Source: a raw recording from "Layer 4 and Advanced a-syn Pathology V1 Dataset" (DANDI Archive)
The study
Alpha-synuclein preformed fibrils, which seed Lewy-like aggregates as in Parkinson's disease and Lewy body dementia, were injected into mouse primary visual cortex (V1), and neuronal calcium was imaged there in vivo months later. The files do not say which mice got fibrils and which, if any, were controls.

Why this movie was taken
It is one of many runs collected to follow V1 activity, here at a late stage, 12 months after injection. Live Thy1-jRGECO1a mouse 1161, spontaneous activity run. Two-photon imaging of jRGECO1a, a red calcium indicator in excitatory neurons that brightens when they fire; it does not label aggregates. Left: fluorescence, fixed contrast. Right: same field, rise above each pixel's 30th percentile in this clip (dF/F), black 0% to white +30%; fine speckle is noise and embossed edges are tissue motion. Excerpt of 600 of 3000 raw frames (10 per s), 4 averaged per frame: 150 frames, 0.4 s apart, 0 to 59.6 s. Frames were rigidly aligned and smoothed in time and space, so brief events are blurred; bleaching was not corrected. Scale not recorded; picture may be rotated or mirrored. Not chosen for its content; it may be uneventful.

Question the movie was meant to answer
Does fluorescence change during this spontaneous run, and if so where, when, and in single spots or across the field?

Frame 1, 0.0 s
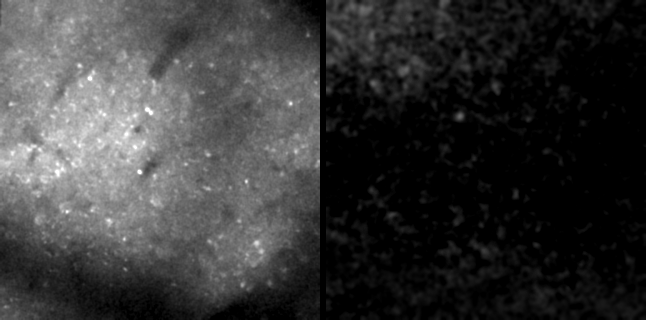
Excitatory neurons of primary visual cortex are carrying jRGECO1a here, and at this moment they are mostly quiet. When such a neuron fires, voltage-gated channels admit calcium, which binds the indicator and brightens it within tens of milliseconds; the slower decay, as calcium is cleared, makes bursts easier to see than single spikes. The labelled tissue is a diffuse felt of dendrites and axons with few clearly outlined cell bodies. Dark streaks and small dark profiles running through it are probably blood vessels, which lack indicator and shadow what lies beneath. The many compact bright puncta need not be active: jRGECO1a is known to accumulate in lysosomes, and lipofuscin is plausible in an animal this old. They cannot be read as alpha-synuclein aggregates, which are unlabelled.

With no stimulus imposed, recurrent cortical input and behavioural state should drive any firing. The run asks whether that activity appears as isolated cells or a shared network rise, though this mouse's fibril status is unknown. Now, dF/F is near baseline almost everywhere. One compact spot beside a small vessel profile is modestly raised, possibly a cell or process with residual calcium, and a weak haze covers one edge of the tissue, where slight focus drift is equally possible.

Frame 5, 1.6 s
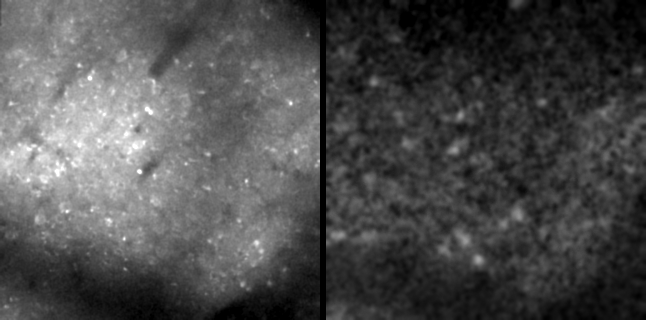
The network moves from quiet to a shared, low-amplitude rise, probably because many excitatory neurons are being recruited together by recurrent input or a change in arousal. Up to 0.8 s, activity is sparse: one or two compact spots brighten alone and then fade. From 0.8 s the neuropil lifts across much of the field and keeps climbing through 1.6 s, reaching only about 6% above baseline. Dendrites and axons of many cells contribute to this felt, so it can report population firing even where no single cell stands out.

Several discrete spots, probably somata or thick dendrites, rise with it, including a loose cluster near the dim lower margin. The spot raised at the start fades, then brightens again in the same place, which favours a repeatedly active cell or process.

Puncta that hold jRGECO1a in lysosomes respond less to calcium (PMC4846379), and here the fixed bright puncta keep their contrast while the felt between them brightens. A true rise in neuropil calcium therefore explains the diffuse lift better than tissue movement, though a small focus change cannot be excluded.

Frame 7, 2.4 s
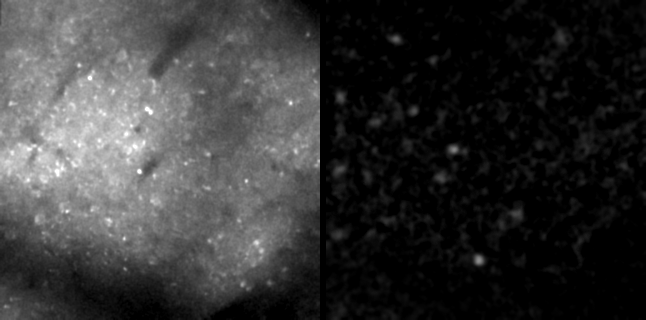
The shared rise ends here, leaving a sparse set of excitatory neurons or their processes still carrying calcium. The neuropil signal eases by 2.0 s, then falls to baseline almost everywhere by 2.4 s. If the rise was population firing, recruitment probably stopped and pumps and buffers cleared calcium from many fine dendrites and axons. In Thy1-jRGECO1a neurons the indicator loses half its signal in about 0.1 to 0.2 s (PMC6181368), so a fall this steep is what clearance would give. The fixed bright puncta do not dim with it, which makes a focus shift a weaker explanation.

The compact spots follow their own timing. One beside the small central vessel profiles peaks near 2.0 s and is still raised at 2.4 s; another at the lower margin also outlasts the haze, while its cluster neighbours fade. A few others emerge, one by 2.0 s and weaker ones by 2.4 s. This independence favours local activity, probably in single cells or thick dendrites, which must go on firing to hold their signal against so fast a decay.

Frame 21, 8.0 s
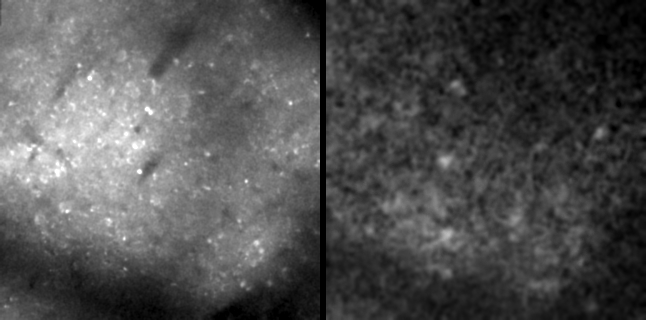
V1 goes from sparse activity through two field-wide lows into a second shared rise, in which many excitatory processes are probably recruited together. At 3.2 s a faint neuropil lift accompanies a few different spots. By 4.4 s the whole field, vessel shadows and dim margin included, lies about 7% below baseline; it recovers by 5.6 s and dips again by about 6% between 6.4 and 6.8 s. Through these lows the fixed bright puncta stay as bright against their surroundings as before, so quieter firing in the processes that fill the neuropil explains them better than a focus or signal-level shift. Vessel shadows probably dim too because scattered neuropil light fills them. At 5.2 s the recovery grades smoothly from already raised at the upper edge to still low in the lower field.

Several compact sources, probably somata or thick dendrites, stand out in the recovering upper field at 5.2 s. Others appear by 7.2 s, and one on the far side stays raised through 8.0 s.

The neuropil then climbs within about 0.8 s to some 7% above baseline, and to twice that just above the dim lower margin, while new spots join near the central vessel profiles. This regional weighting supports network firing.

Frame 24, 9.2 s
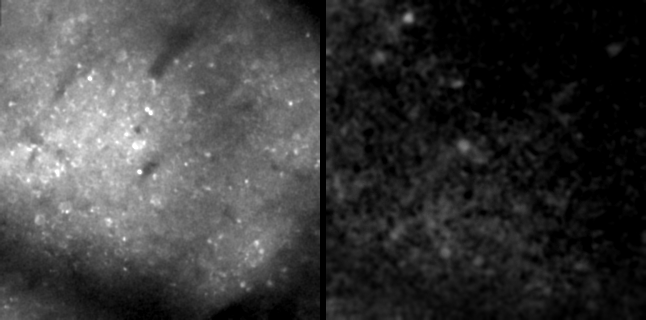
The second shared rise holds through 8.4 s and then collapses over about 0.8 s, probably as recruitment stops and calcium is cleared from many fine processes. The neuropil does not fall evenly: the upper far corner slips just below baseline by 8.8 s, while the tissue above the dim lower margin keeps about half its rise at 9.2 s. Locally sustained firing would leave such a gradient, and because fixed puncta keep their contrast, a tilted focus drift is the weaker explanation.

Finer structures are more telling. Above that margin, a short curved streak, probably a dendrite, brightens at 8.4 s, persists at 8.8 s and is nearly gone at 9.2 s. It has no dark partner, so it does not look like a motion edge. Near the central vessel profiles, one source fades after 8.4 s while a separate neighbour, lying on a brightly labelled body, takes over. By 9.2 s two spots have appeared near the upper near-side corner, against the falling background, so some cells or processes are probably active outside the shared event.

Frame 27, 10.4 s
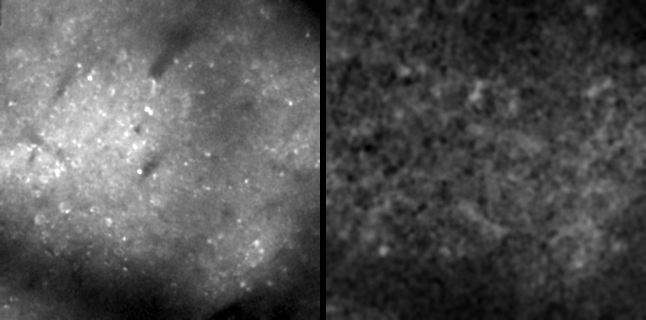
The network enters a third shared rise after a brief lull, probably as many excitatory processes are recruited together again. The neuropil stays low through 9.6 s, lifts slightly on the far side by 10.0 s, then climbs across most of the field by 10.4 s. It is now strongest on the far side and over the punctate cluster near the lower margin, whereas the previous event favoured tissue further toward the middle. Different sets of processes being recruited would explain this; the near-side vessel profiles keep their contrast, so a tilted focus or tissue shift is less likely.

The two sources near the upper near-side corner peak at 9.6 s, while the neuropil is quiet, and are lost in the background by 10.4 s. This strengthens the case for local firing outside shared events. The source near the central vessels fades by 10.0 s, as a short process at the end of the large vessel shadow brightens. That is probably a dendrite filling with calcium, though displacement beside the vessel could mimic it.

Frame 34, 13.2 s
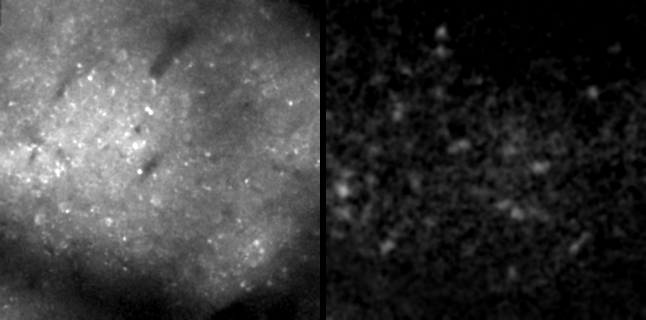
One excitatory cell or thick process fires strongly while the surrounding network rises only slightly. The brightly labelled body between the central vessel profiles is unremarkable at 11.2 s. By 12.0 s it exceeds the +30% scale, stays high through 12.8 s and is fading fast at 13.2 s, brightening visibly in raw fluorescence too. Nearby puncta do not change alike and no matching dark edge flanks it at onset, so motion explains it poorly. A burst of spikes, sustaining calcium entry until firing stops and pumps clear it, is most likely.

Around it, the third shared rise peaks at 10.8 s, about 10% above baseline and strongest over the far side and the lower punctate cluster. It ebbs through 11.6 s, returns at 12.0 to 12.4 s nearer the middle and near side, then collapses to about 2% by 13.2 s, as the fast clearance of this indicator would allow. Against that fall, sources persist near the near-side edge and mid-field, and a short streak, probably a dendrite, strengthens by the lower punctate cluster. Local firing thus outlasts the shared rise.

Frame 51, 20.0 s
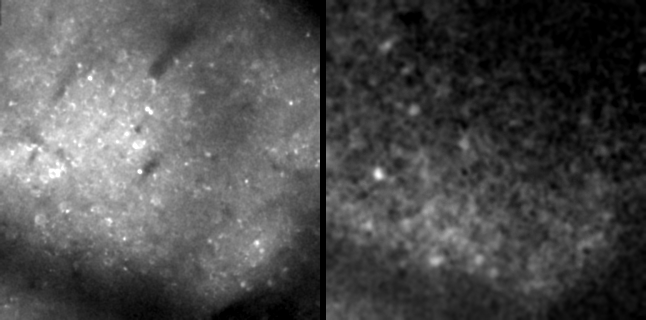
V1 passes from scattered local activity through a field-wide low into another regional rise. Around 14.0 s a few sources light the upper near side, one of them clearly; by 15.6 s activity favours the punctate cluster near the lower margin, with two discrete spots beside it, while the rest of the field stays near baseline. Most discrete sources differ from one moment to the next, as expected if separate cells or dendrites fire briefly. A short shared lift at 17.2 s, only about 4%, brings the body between the central vessels up again, and it is raised once more near 20.0 s, so it is probably reactivated.

From 17.6 s the neuropil sinks, first on the lower near side, until the whole field is about 8% below baseline at 18.4 s. Synchronous silence is the likelier reading, because the fixed puncta keep their contrast. The rebound by 20.0 s lifts the tissue above the dim margin by about 16% while the upper far corner barely moves, which suggests regional recruitment. One body in the bright near-side cluster rises well above its surroundings, also in raw fluorescence, and is the stronger evidence for local firing.

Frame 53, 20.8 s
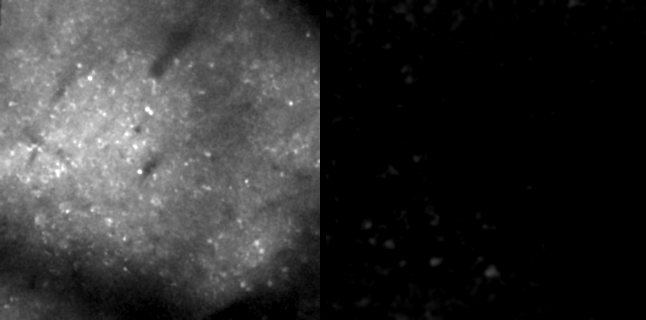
The regional rise collapses within 0.8 s, probably as recruitment stops and the fast indicator follows the falling calcium. At 20.4 s the neuropil fades from the upper far corner inward while tissue above the dim margin stays raised, as longer local firing there would produce. By 20.8 s the field is about 3% below baseline. The body between the central vessels and the near-side cluster dim until mainly their brightest puncta stand out. Those puncta stay where they were and keep their brightness, so this looks like calcium leaving the cytoplasm around fixed, probably lysosomal, indicator rather than a change of plane.

Local activity remains the firmer evidence. The near-side body already dims by 20.4 s, before the abrupt loss, and is at baseline by 20.8 s, consistent with calcium clearance. Above the margin, one source persists while a neighbour strengthens at 20.4 s as the neuropil falls; both remain faintly raised at 20.8 s. These are probably separate somata or thick dendrites with their own calcium timing.

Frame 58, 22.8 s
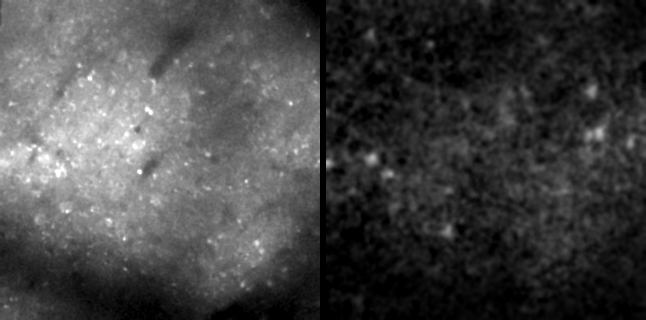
V1 sinks into another field-wide low, about 6% below baseline at 21.2 s, and then recovers region by region, probably as firing returns to different parts of the tissue at different times. Signal returns gradually from the upper field through 22.4 s, then jumps across the middle and far side by 22.8 s. As it jumps, the body between the central vessels fills out again but barely exceeds its surroundings, so this cell adds little evidence of its own firing. The fixed puncta hold their contrast through low and recovery, which favours changing neuropil calcium over a change of depth.

Discrete excitatory sources keep separate timing. A body near the upper far corner brightens at 21.6 s, also in raw fluorescence, peaks at 22.0 s, stays raised through 22.4 s and fades just as the field rises, the opposite of what a shared cause would give. On the far side, one source strengthens at 22.4 s and becomes a close pair by 22.8 s, probably neighbouring cells or dendrites. The two near-side cluster sources appear only with the jump, so they may be cells recruited within the shared rise.

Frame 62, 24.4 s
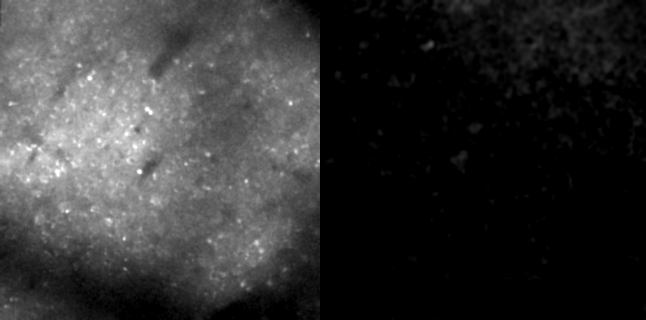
V1's shared rise peaks at 23.2 s, about 6% above baseline, and then collapses, probably as many processes stop firing together. The neuropil is already dimmer at 23.6 s and about at or just below baseline almost everywhere by 24.0 s. The upper far corner does the opposite, rising by 24.4 s as the rest goes dark, so it seems to follow a different schedule from the tissue below it. The body between the central vessels dims back to its puncta, as calcium clearance would leave it, and the vessel profiles keep the same contrast. A small tilt of focus could add to the gradient but is not needed to explain it.

One excitatory soma or thick process keeps its own timing. At the lower edge of that central body, a compact source appears at 23.2 s and brightens further at 23.6 s as the neuropil falls, suggesting a brief local burst. It weakens by 24.0 s and is nearly gone at 24.4 s, a decline over about 0.8 s that probably reflects firing tapering off and calcium being cleared. The far-side pair and the source above the dim margin fade by 23.6 s, before the lowest point.

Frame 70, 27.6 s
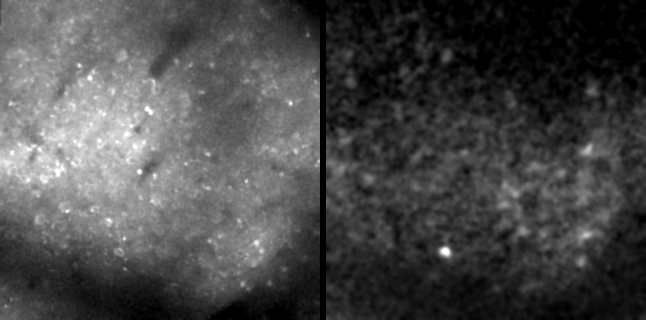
One excitatory neuron near the dim lower margin produces this interval's clearest calcium event. Absent through 26.4 s, its soma is rising at 26.8 s, reaches the top of the 30% scale at 27.2 s and stays there at 27.6 s. It also appears in raw fluorescence as a small ring, as expected if indicator fills the cytoplasm around a darker nucleus. A burst of spikes is likely; refocusing does not easily explain so isolated a rise.

A separate soma or thick process, slightly farther from the margin, is faint at 24.8 s, strong from 25.2 to 26.0 s and fading by 26.4 s, so the two probably fire in succession. Near the large vessel, another source peaks around 25.2 s and is lost by 26.0 s, when a rounded neighbour becomes visible.

The neuropil recovers patchily, then climbs from 27.2 s, most strongly around the lower far-side punctate cluster and the far side. The upper far corner, raised earlier, is now only at its baseline. With the fixed puncta unchanged, this shifting balance is better read as regional recruitment than as tilted focus.

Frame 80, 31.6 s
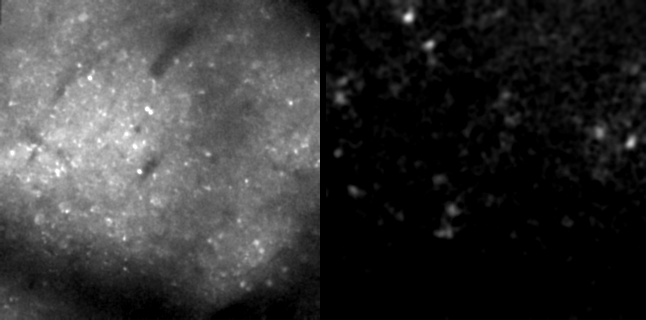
V1's shared rise peaks at 28.0 s, about 8% above baseline and 15% on the far side, and neighbouring excitatory neurons near the dim lower margin then fire in succession. The margin cell that burst at 27.6 s is fading by 28.4 s and near baseline at 28.8 s. The soma slightly farther from the margin, already active at 25.6 s, now fires again and much harder: faint at 28.4 s, it passes the +30% scale at 28.8 s, stands about 70% above baseline at 29.2 to 29.6 s, and declines through 31.2 s to a residue at 31.6 s. This favours a longer spike train, with continued calcium entry.

With the shared peak, a far-side source exceeds 50% at 28.0 to 28.4 s with a diffuse skirt, perhaps its dendrites, while two others nearer the middle come and go. The central-vessel body brightens at 29.2 to 30.0 s as the neuropil falls, suggesting reactivation. In the upper field one source passes the scale from 29.6 to 30.8 s beside a weaker neighbour, and a far-side pair is clear by 30.8 s. All persist at 31.6 s as the neuropil drops below baseline in the lower field, so local firing outlasts the shared event.

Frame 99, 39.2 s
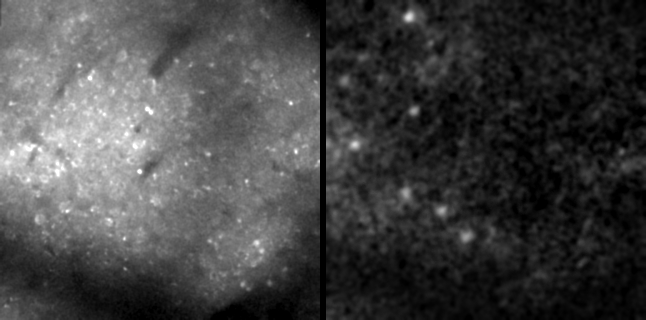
Excitatory neurons in the upper near-side field fire in overlapping but separate bouts, before another field-wide low. Two sources, faint to moderate at 31.6 s, exceed the +30% scale by 32.8 s and remain strong at 34.0 s. The one nearer the edge briefly carries a tapering extension, probably a proximal dendrite filling with calcium alongside its soma; tissue motion could exaggerate its outline. A neighbour becomes bright only by 34.0 s, and a far-side source peaks near 50% at 33.2 to 33.6 s, so recruitment is staggered and not confined to one corner. The diffuse neuropil rise is far weaker, about 5% at 33.2 s.

The two upper cells fall back over about 1.2 s, from 34.0 to 35.2 s, slower than the indicator's own decay, so their firing probably tails off. The neuropil sinks over the same time to about 7% below baseline at 35.6 s, probably a quiet state, since the fixed puncta do not dim. The upper-field source that fired near 30 s reappears by 34.8 to 35.2 s, strengthens by 36.8 s, weakens at 38.0 s and is raised again at 39.2 s, consistent with repeated firing.

By 39.2 s, near-side neuropil recovers modestly. A source in the bright near-side cluster and three separate ones toward the dim margin accompany it, suggesting local activity within a weak regional rise.

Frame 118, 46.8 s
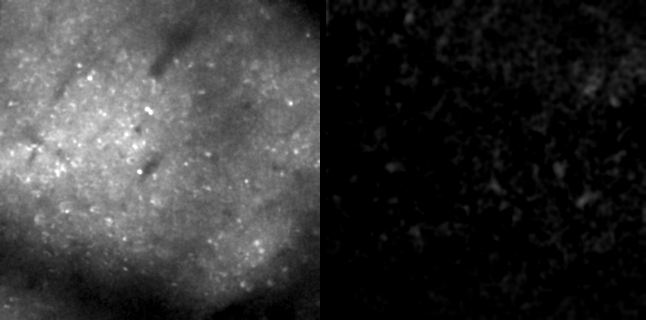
V1 alternates between shallow lows and weak shared rises, with brief activity in a few excitatory cells or thick processes. The regional rise peaks at 39.6 to 40.0 s, about 5%, and is gone by 40.8 s, when most discrete sources have faded. A smaller lift follows at 42.4 s, mainly in the lower field. One source beside the central vessel profiles is raised at 41.6 s, and a near-side source modestly at 43.2 to 43.6 s against a low field.

The neuropil lifts again from 44.0 s and peaks at 44.8 s, about 5%, more on the far side than the near side. Sources join it in sequence: the margin soma that burst at 27.6 s is active again at 44.0 s, a compact source beside the lower central vessel peaks at 44.4 s, and at 44.8 s a close pair near the upper central vessel and a far-side source, reaching about 30%, light together. As the field falls at 45.2 to 45.6 s, one member of the pair and the far-side source outlast the rest, which favours local firing.

By 46.0 s the field is about 6% below baseline, beginning to recover at 46.8 s. Fluorescence shows no downward trend over these repeated lows, so bleaching does not explain them; shared quiet of the neuropil is more likely.

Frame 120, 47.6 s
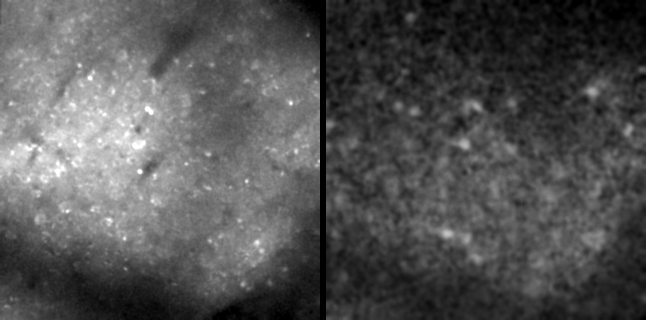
V1 leaves its low state in a shared rise, probably as many excitatory processes are recruited together. The neuropil lifts broadly by 47.2 s, about 4%, then climbs to about 8% by 47.6 s. The central-vessel body brightens ahead of its surroundings in both steps, its diffuse signal filling in around the same fixed puncta, so modest firing of that cell is likely. The upper far corner lags throughout. Because puncta across the field keep their contrast, a return to focus is not needed to explain the rise, though a small contribution cannot be excluded.

Discrete excitatory sources differ in timing. Near the dim margin, the soma that burst at 25.6 and 29.6 s brightens at 47.2 s and strengthens at 47.6 s, when two fainter neighbours join, suggesting staggered recruitment. A source at the upper field edge instead peaks at 47.2 s and fades as the neuropil rises, favouring local activity. Far-side sources strengthen late; those beside the upper central vessel adjoin dark patches, so motion may contribute there.

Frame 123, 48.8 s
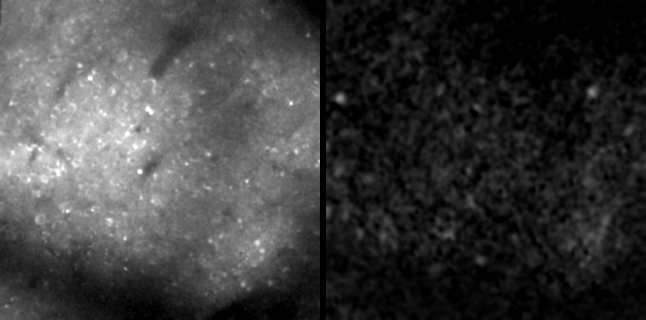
V1's shared rise peaks at 48.0 s, most strongly in and around the lower far-side punctate cluster at about 15%, then collapses to about 2% by 48.8 s. The central-vessel body dims together with the first drop at 48.4 s, leaving its puncta in place, as calcium clearance would. The far-side cluster's neuropil stays about 10% raised through that step, probably because firing lasts longer there.

Three neighbouring excitatory sources near the dim margin peak in succession: the first is already strong at 47.6 s, the second strengthens at 48.0 s, and the third becomes brightest then, stays raised at 48.4 s and is faint by 48.8 s. This staggered timing supports local activity within the shared rise. Above the cluster, a broader, partly ring-shaped source, probably a soma, appears at 48.0 s and is nearly gone by 48.8 s. Against the darkened field, an upper far-side source persists and a new one brightens at the upper near-side edge, suggesting separate local firing.

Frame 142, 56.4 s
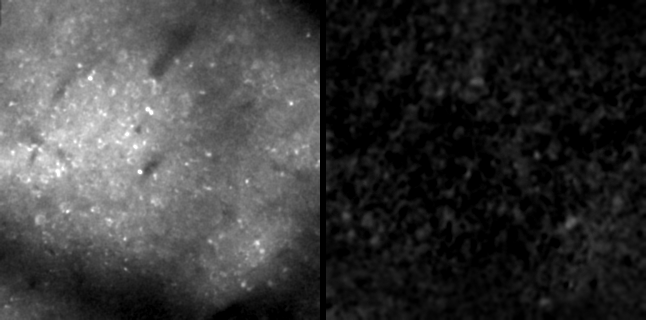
V1 goes through two more shared rises, each followed by a shallow low, while excitatory cells keep firing on separate schedules. The neuropil lifts by 50.0 s, first around the lower far-side punctate cluster, peaks at 50.8 s about 7% above baseline, and falls to about 3% below it at 53.2 to 53.6 s. A second rise, nearly as large, peaks at 54.4 to 54.8 s and collapses to about 4% below baseline at 55.6 s. The fixed puncta keep their contrast, so waves of recruitment and quiet fit better than defocus.

Three upper near-side sources in a row are staggered: the innermost is raised at 50.0 s, all three at 51.2 s, and the outer two again from 54.0 s, the outermost brightest at 54.4 to 54.8 s, consistent with repeated firing. The upper far-side source of 48.8 s peaks at 49.2 s and again at 52.8 s, as a source at the near-side edge by the dim margin reaches about 45%, against the falling field. Two margin sources follow: the second of the 48.0 s trio at 54.0 s, then at 55.2 s the soma that burst at 27.6 and 44.0 s, still bright as the field falls.

By 56.4 s only weak sources remain, and the neuropil is just beginning to recover.

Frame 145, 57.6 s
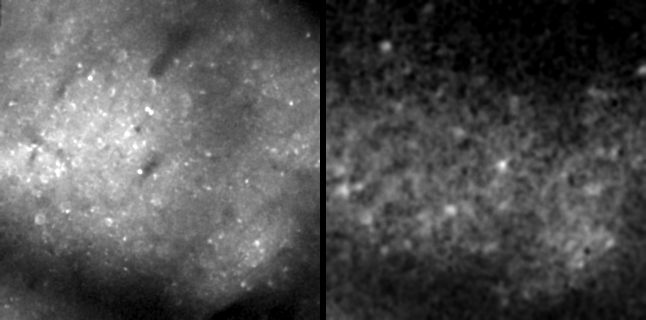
V1 rises out of its low in another shared event, but one excitatory source fires ahead of it. That source, probably a soma or thick dendrite between the upper near-side field and the central vessels, appears at 56.8 s while the neuropil is still low. It holds through 57.2 s and is nearly gone by 57.6 s as the surroundings brighten. With no dark partner, it favours a brief local burst over refocusing or motion.

The neuropil climbs from 57.2 s in a broad middle band and around the lower far-side punctate cluster, reaching 11 to 14% there by 57.6 s, while the upper far corner stays at its baseline. The vessel shadows keep their contrast and the fixed puncta theirs, so regional recruitment is the better explanation.

A source toward the dim margin strengthens steadily from 56.8 s, whereas near-side cluster sources join only at 57.6 s, suggesting staggered recruitment. A source beyond the lower central vessel is rising by 57.2 s and brightest at 57.6 s, but an adjoining dark spot makes motion possible.

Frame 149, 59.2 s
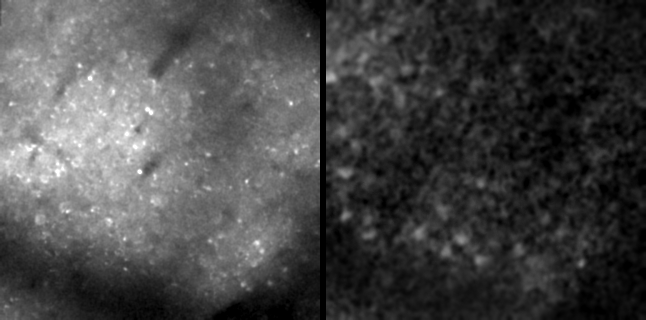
V1's last shared rise peaks and ebbs, probably as recruitment declines. The neuropil is strongest at 58.0 to 58.4 s, about 9% above baseline and 16% around the lower far-side punctate cluster, then fades stepwise but is still about 5% raised at 59.2 s. This slope is gentler than the abrupt collapses, as expected if firing tapers off instead of stopping together. The upper far corner again runs late, rising a little as the rest falls.

Excitatory sources again keep separate timing. The one beyond the lower central vessel stays bright at 58.0 s and decays smoothly through 58.4 s, as calcium clearance would, when an upper far-side source peaks. An upper near-side patch lights at 58.4 s and lingers, perhaps several cells or dendrites. Near-side sources persist through 58.8 s, and a row along the dim margin stands out at 59.2 s as the neuropil falls, favouring local firing. A source in the far-side cluster borders a fixed dark spot, so displacement may explain it.

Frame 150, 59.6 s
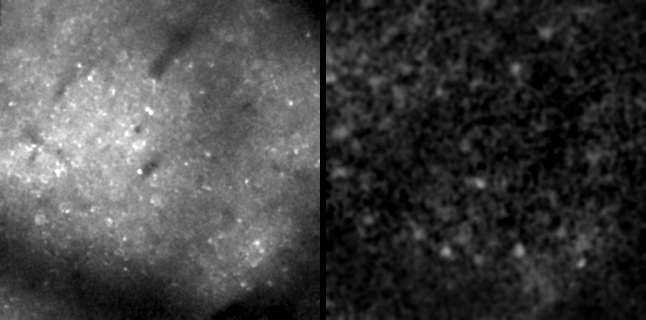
V1 ends the excerpt coming down from its last shared rise, with calcium still raised in a few separate excitatory cells or processes. The neuropil sinks slightly further but stays about 4% above baseline, and the upper near-side patch and near-side sources dim with it, as calcium clearance would allow.

The row along the dim margin now splits: two sources toward its middle fade, while two neighbours strengthen and a third, farther out, holds. A source beside the lower central vessel also brightens. A uniform focus change would not easily make close neighbours diverge, so separate firing is more likely, though these changes are small. In the upper field, one source strengthens over a fixed bright punctum near the large vessel, so displacement could mimic it; a weaker one appears beyond it.

Over the minute, fluorescence changed both in single spots and across the field. The spots are the firmer evidence of firing. The field-wide swings lie in the diffuse neuropil and leave the fixed puncta unchanged, which favours shared neuropil calcium over depth shifts, and nothing here shows an effect of alpha-synuclein.

